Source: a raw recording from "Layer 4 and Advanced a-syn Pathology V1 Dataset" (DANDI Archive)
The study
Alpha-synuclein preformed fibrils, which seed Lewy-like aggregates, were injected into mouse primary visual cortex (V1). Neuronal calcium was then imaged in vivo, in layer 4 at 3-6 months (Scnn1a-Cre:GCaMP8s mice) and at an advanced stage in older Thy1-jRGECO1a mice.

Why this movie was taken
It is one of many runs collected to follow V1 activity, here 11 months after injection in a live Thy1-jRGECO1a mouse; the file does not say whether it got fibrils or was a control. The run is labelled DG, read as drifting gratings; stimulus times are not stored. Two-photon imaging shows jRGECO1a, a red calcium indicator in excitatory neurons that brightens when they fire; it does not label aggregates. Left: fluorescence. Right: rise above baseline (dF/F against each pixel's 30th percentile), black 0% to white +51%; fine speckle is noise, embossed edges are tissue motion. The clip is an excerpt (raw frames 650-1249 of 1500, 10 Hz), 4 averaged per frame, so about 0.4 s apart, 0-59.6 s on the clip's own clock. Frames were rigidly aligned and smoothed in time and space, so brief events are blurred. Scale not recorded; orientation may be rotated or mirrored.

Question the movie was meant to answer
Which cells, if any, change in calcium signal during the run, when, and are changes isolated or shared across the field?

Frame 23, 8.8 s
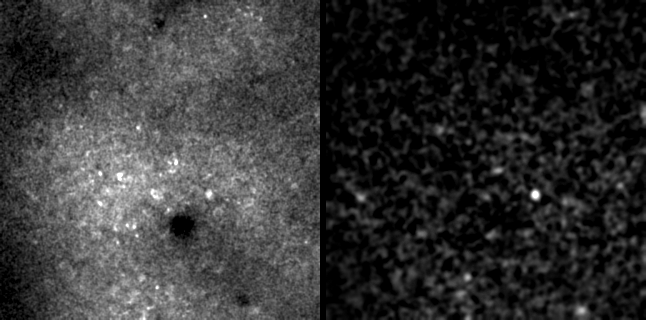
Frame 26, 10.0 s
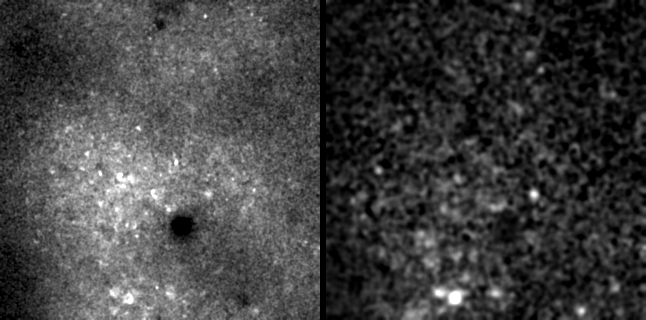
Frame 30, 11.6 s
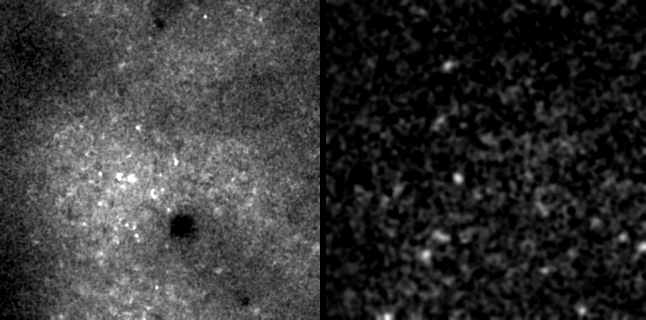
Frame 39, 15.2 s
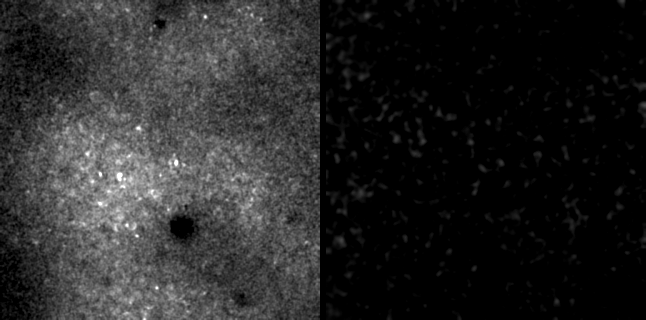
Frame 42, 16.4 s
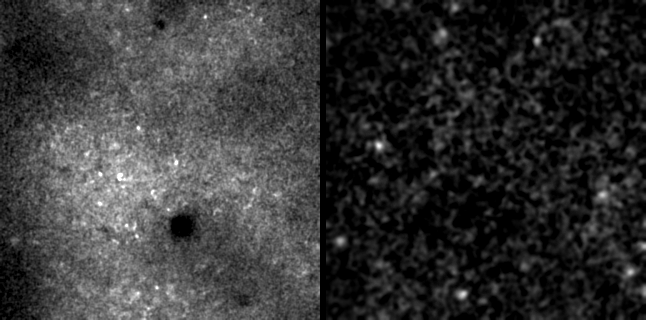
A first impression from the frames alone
Edge neuron recurs in roughly opposite phase to the rhythmic margin cell. Frames: a source at one fixed edge position is raised near 11.6, 19.6, 23.6, 27.2, 31.6-32.4 and 35.6 s, with weaker appearances near 6.8, 13.6, 16.8 and 36.8 s. The margin cell rises near 2, 6, 10, 14, 18 and 22 s, so the edge source often comes about half a 4 s cycle later. At 19.6 and 35.6 s it is up while the neuropil is at or near a low. It is not obvious after about 37 s. Inference: this could be an offset-responsive cell, a cell released when gratings stop, or a cell tuned to a different part of the cycle. The notes treated it as firing independently. Main alternative: the cut body moves in and out of view with small, cycle-linked sideways motion.

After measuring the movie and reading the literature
Edge neuron fires repeatedly, then stops; rhythm unproven
A nerve cell cut by the edge of the picture really does light up again and again for about 30 seconds and then goes quiet, and its biggest flashes tend to fall between those of another, rhythmic cell, but the clip is too short to show that it follows an opposite visual rhythm.

The test that would establish opposite-phase locking came out against it. Counting all its events, the edge source has 8 peaks with R=0.65 at 4 s, below the threshold that the margin cell passes easily with 14 peaks and R=0.93. The decisive test, stimulus-aligned averaging over 1500 raw frames, could not be run: only this 60 s excerpt is available and stimulus times are not stored.

What is seen is solid. A body cut by the right edge brightens by 40-68% at about 7, 12, 19.6, 24, 27.6, 32 and 36.4 s, with smaller rises at 9.6 and 16.8 s, then stays within 12% from 39 s on. Matched regions along the edge mostly reach only 11-26%.

Sideways motion, the reader's main alternative, is close to excluded. Shifts are about 0.2 px and equal when the source is bright or dark, a static spot 13 px away correlates only 0.09, and 20 late frames with matched shifts show no source. Axial motion was not measured.

The phase evidence is mixed. All 7 large events fall near the start of the 4 s cycle, some 1.5 s after the margin cell (R=0.80; p=0.003 to 0.033 under three nulls). Adding smaller events removes this: 10 events give R=0.41 and 13 give p=0.15. Nulls on 10 events or the whole trace give p=0.06-0.38. The cell and threshold were chosen after looking.

Processing could not have created the transients, since they are in the fluorescence panel as well as the dF/F panel. Averaging and 1-2-1 smoothing blur timing by about 0.4 s; that error alone moves R between 0.63 and 0.88. Excerpting matters most: about eight active cycles are too few, and the silence after 39 s may be only a pause.

The same cell was not in the other two movies of this mouse. Locked sources with split phases occur in 2 of 3 other grating movies (4 and 9 sources), and in neither spontaneous movie, where 0 of 14 testable sources passed. In this field only 2 of 12 passed, both near the margin cell's phase. A late-phase V1 cell would therefore be ordinary, but this one is not shown to be one.

I judge loose late-phase locking and unlocked bursting equally likely, about 45% each. Offset response, release and tuning are untested, and nothing links this to alpha-synuclein. The nearest opened paper, PMC4537103, already describes delayed V1 responses after a grating flash. No source paper was found. Nothing established here is new.

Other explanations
1. Spontaneous or state-linked bursting without stimulus locking, irregular 3-8 s intervals happening to fall late in the cycle: about 45%. For: 10-event permuted p=0.38, gamma p=0.21, AR(2) p=0.21; failed strict test; stops for 20 s. Against: 7 large events, p=0.003-0.033; 0 of 3 active 32 s windows with at least 6 peaks reached R>=0.8 in the same mouse's spontaneous movie, though 3 is too few to exclude it.
2. Cut body moving in and out with sideways motion: about 3%. Against: shift SD 0.2 px; static gradient about 1% per px; x shift the same when up (0.07 +/- 0.11) and down (0.10 +/- 0.12); 20 late frames with matched shifts stay at or below 10%; static spot 13 px away correlates 0.09; a 0.5 px test shift was recovered as 0.46-0.48. For: motion regressors explain 15% of variance, and x shift correlates -0.29 to +0.29 depending on region and window. Axial motion was not measured directly.
3. Two or more overlapping sources at the edge: about 7%. Peak rows 247-249, but column 315-316 at 27.6 and 36.4 s against 319 in the other 5 large events.
4. Alpha-synuclein pathology as cause: untested, no evidence; injection status unknown.

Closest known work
Nearest opened: PMC4537103 (passages read). Flashed gratings in awake mouse V1 evoke an early and a long-delayed response (hundreds of ms after the flash, lasting about 2 s), seen by patch clamp and calcium imaging; it also mentions the well-known OFF response. Same: V1 activity displaced from the main response. Differs: brief flashes with known timing, and no evident late LFP for flashes over 200 ms. Left as new: nothing established, only one unidentified edge cell with uncertain phase.
PMC6181368 (passages read): Thy1-jRGECO1a mice, V1 drifting gratings, half-decay 110-180 ms. Same indicator and region; no offset class described in the passages read. Fast decay makes slow dye kinetics an unlikely cause of a 1.5 s lag (inference).
PMC8643497 (passages read): fibril-seeded mice, raised spontaneous activity and synchrony in somatosensory layer 2/3. Different area; no visual phase analysis seen.
PMC10849505 (not opened; abstract opening only): V1 activity at the time of an omitted stimulus.

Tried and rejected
Sideways or vertical motion as the cause. Noise or neuropil leak. Repeated frames (none) and saturation (0.1% of pixels). Following the same cell in other runs (different field). Fourier phase counts on surround-subtracted traces, because subtraction can make false opposite-phase sources; replaced by event peaks, checked on unsubtracted traces. The a check selection, because its noise estimate excluded the known rhythmic margin cell; repeated with a fast-noise estimate in a check. Could not be run: full 1500-frame phase test, stimulus-aligned averages, axial motion.

